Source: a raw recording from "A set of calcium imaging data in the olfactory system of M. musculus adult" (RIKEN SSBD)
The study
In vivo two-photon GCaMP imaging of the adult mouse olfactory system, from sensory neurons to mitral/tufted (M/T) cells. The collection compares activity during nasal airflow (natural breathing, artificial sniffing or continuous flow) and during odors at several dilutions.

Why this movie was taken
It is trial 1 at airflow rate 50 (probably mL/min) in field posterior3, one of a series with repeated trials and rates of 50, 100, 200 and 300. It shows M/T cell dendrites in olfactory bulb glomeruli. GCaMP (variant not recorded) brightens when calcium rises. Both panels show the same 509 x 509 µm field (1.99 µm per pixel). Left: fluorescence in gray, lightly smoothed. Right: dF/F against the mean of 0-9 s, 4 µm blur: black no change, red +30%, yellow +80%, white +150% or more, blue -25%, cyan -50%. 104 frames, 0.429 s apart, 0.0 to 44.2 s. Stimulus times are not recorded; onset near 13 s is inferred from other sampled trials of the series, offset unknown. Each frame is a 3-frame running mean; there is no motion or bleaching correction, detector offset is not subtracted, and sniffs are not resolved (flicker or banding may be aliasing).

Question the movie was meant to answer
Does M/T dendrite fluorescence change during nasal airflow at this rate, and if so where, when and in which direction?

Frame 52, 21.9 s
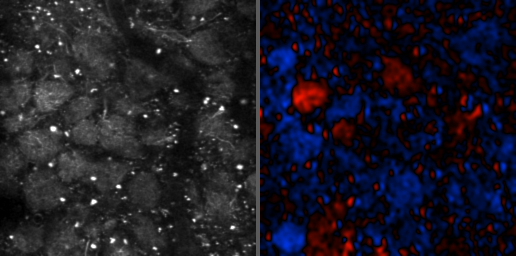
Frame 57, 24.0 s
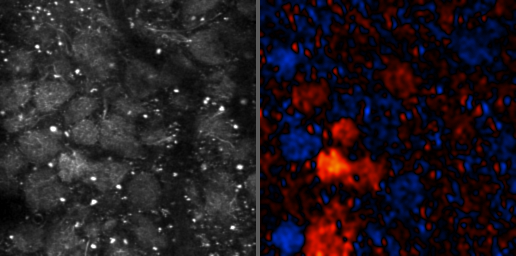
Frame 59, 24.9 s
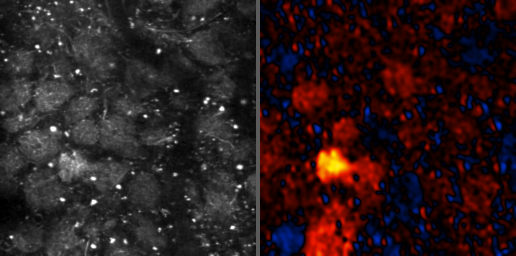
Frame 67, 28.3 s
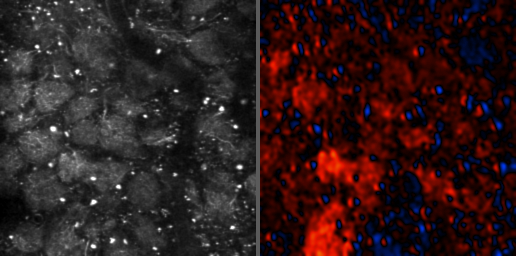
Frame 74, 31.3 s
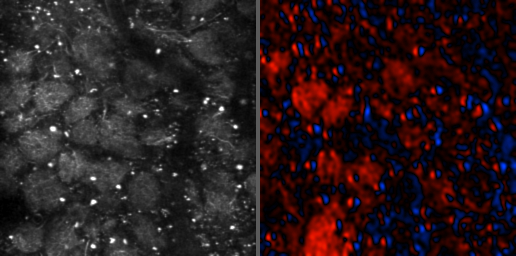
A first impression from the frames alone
A glomerulus that prefers the inferred end of airflow to its start. Frames: this tuft responds modestly at onset, then jumps from near baseline at 22.3 s to about +40-45% at 24.0 s and +70% near 25.3 s, and decays over several seconds. Its right partner reaches only about +20%. The notes report the jump between 23 and 25 s in all six trials. Inference: receptor-type-specific sensory input may be driven by falling pressure or flow, or the tuft may rebound from inhibition. It shows no deep preceding dip of its own, which makes simple post-inhibitory rebound less attractive. The offset time is inferred, not recorded.

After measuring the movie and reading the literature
One smell-map glomerulus fires when airflow seems to stop
In a mouse's olfactory bulb, one glomerulus reacts weakly when air starts to flow through the nose but brightens strongly about ten seconds later, apparently when the flow stops, in all six trials examined.

Flow duration was not varied, no valve trace exists and no flow-free movie is available, so the decisive test of an OFF response cannot be run. What follows concerns one tuft in one field.

When air flows through the nose, most bright glomeruli here answer at the start. One, the left of a pair below a small central glomerulus, answers mainly about ten seconds later. In the main movie its mitral/tufted dendrites rise 20% at onset, return to baseline, then climb to +73% at 25.3 s and decay over seconds. In 6 of 6 trials it has the largest late step in the field and its steepest rise at 24.23 s. The gray panel, puncta, ROI shifts, drift and pre-stimulus steps argue against an artefact. The three-frame mean shifts timing by at most one frame, and residual noise shows the trials are separate recordings.

Does airflow end then? At rates 200 and 300 (2 of 2 trials) two sustained glomeruli fall at 23.8-24.2 s, and a suppressed glomerulus starts recovering at 24.0-24.9 s in 6 of 6. An external offset is the simplest cause. Against it, a small rise precedes the main step in two rate-50 trials, from 22.3-22.7 s, and the central glomerulus marks no offset at rate 50. A fixed delay from onset is not excluded.

The mechanism is untested. A falling-pressure sensor should respond more after stronger flow, yet peaks are 57-73% at rate 50 and 39% at 300, with one trial per higher rate. Disinhibition by the central neighbour fits 200 and 300 but not 50, where it has already fallen. General release from inhibition remains plausible, but the tuft shows no clear dip of its own and rises faster than the suppressed glomerulus recovers. The first reader used the missing dip against rebound; a quiet cell can hide suppression, as PMC6597857 notes for baseline activity. An odor or humidity pulse at switching is also open.

The tuft is not alone: a far-left patch rises late, weakly, in 6 of 6. A lower-left glomerulus also rises late at low rates, but starts before the inferred offset, so I do not count it.

Nearest known is PMC3578271: odor OFF responses in about 2% of responding mouse glomerular regions. Airflow-off responses are known in flies (PMC2603598). What remains new is an apparent airflow OFF preference in one mouse M/T tuft. The probable source paper, Iwata et al. 2017, could not be read and may plot these traces.

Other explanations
1. Sensory-axon OFF drive by pressure/flow change, reverse flow or recovering receptors (about 35% as mechanism). For: local, fast, little dip. Against: a simple falling-flow signal should grow with rate; the peak instead shrinks, from mean 0.67 at rate 50 to 0.39 at 300. Axons not imaged in these movies.
2. Odor, humidity or temperature pulse at valve switching (about 20% as mechanism). For: few glomeruli; smaller at higher flow could be dilution. Against: nothing decisive. Neural, but not an airflow response.
3. Disinhibition by the neighbouring central glomerulus (5% or less): fits 200/300, but at rate 50 that neighbour has fallen to 0.21-0.28 by 20-22 s while the burst is on time and larger.
4. Return to natural breathing alone: unlikely, because the tuft is quiet at 0-13 s and after 38 s; whether the mouse breathes through the nose is unrecorded.
5. Fixed internal delay of about 10 s after onset (about 10-15%): fits fixed timing and the small early rise in 2 of 6; does not explain why sustained glomeruli end and a suppressed one recovers at the same time. Not excluded.
6. Motion, focus, bleed-through, display or running-mean artefact (<2%): checks.

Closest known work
PMC3578271 (nearest; passages read): mouse bulb, OFF responses to odor end, with latency growing with stimulus duration; 2% of 91 responding glomerular regions OFF, 11% inhibited; 4 of 7 odor-inhibited neurons rebounded. Same: glomerulus-scale minority OFF signal. Differs: odor, juxtaglomerular labelling, duration varied. Left as new here: one M/T tuft with an apparent OFF preference for airflow without a stated odor, over 50-300.
PMC6397952 (passages read): M/T cells selective for odor concentration increments or decrements, likened to ON/OFF. Differs: spikes, odor steps, total airflow constant.
PMC2603598 (passages read): Drosophila mushroom body patches selective for airflow off. Same: airflow OFF selectivity. Differs: insect, antennal input.
PMC3027679 (passages read): rat bulb with deodorized flow; no offset burst in passages read.
PMC6597857 (passages read): clean-air inhalation responses and suppression in superficial tufted cells; detecting suppression depends on baseline; post-odor transients can reflect incomplete clearance.
PMC8059884 (passages read): glomerulus-specific slow glutamate input; no OFF burst in passages read.
PMC7335155 (opened): nothing relevant to offset in passages read. PMC3398873 (opened): no match. Grosmaitre 2007 (PMC2227320) not readable.

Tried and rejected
Motion, puncta, display limit, ROI displacement, field-wide brightening and repeated recordings as causes. Running mean: it blurs time by one frame either way and cannot create a 0.5 rise. Central-neighbour disinhibition. Uniqueness: rejected, a far-left patch does it weakly in 6 of 6. I had also listed the lower-left glomerulus at x 68, y 235 as a late responder; rejected as an OFF case, because at rates 50-100 it begins at 20.16-21.88 s, before the inferred offset, and at 200/300 it stays suppressed past it. Growth with flow rate: opposite trend. Dark background as brightness control: uninformative, it rises 49-75% at onset near the display's black level. Ten searches found no mammalian glomerular airflow OFF response.

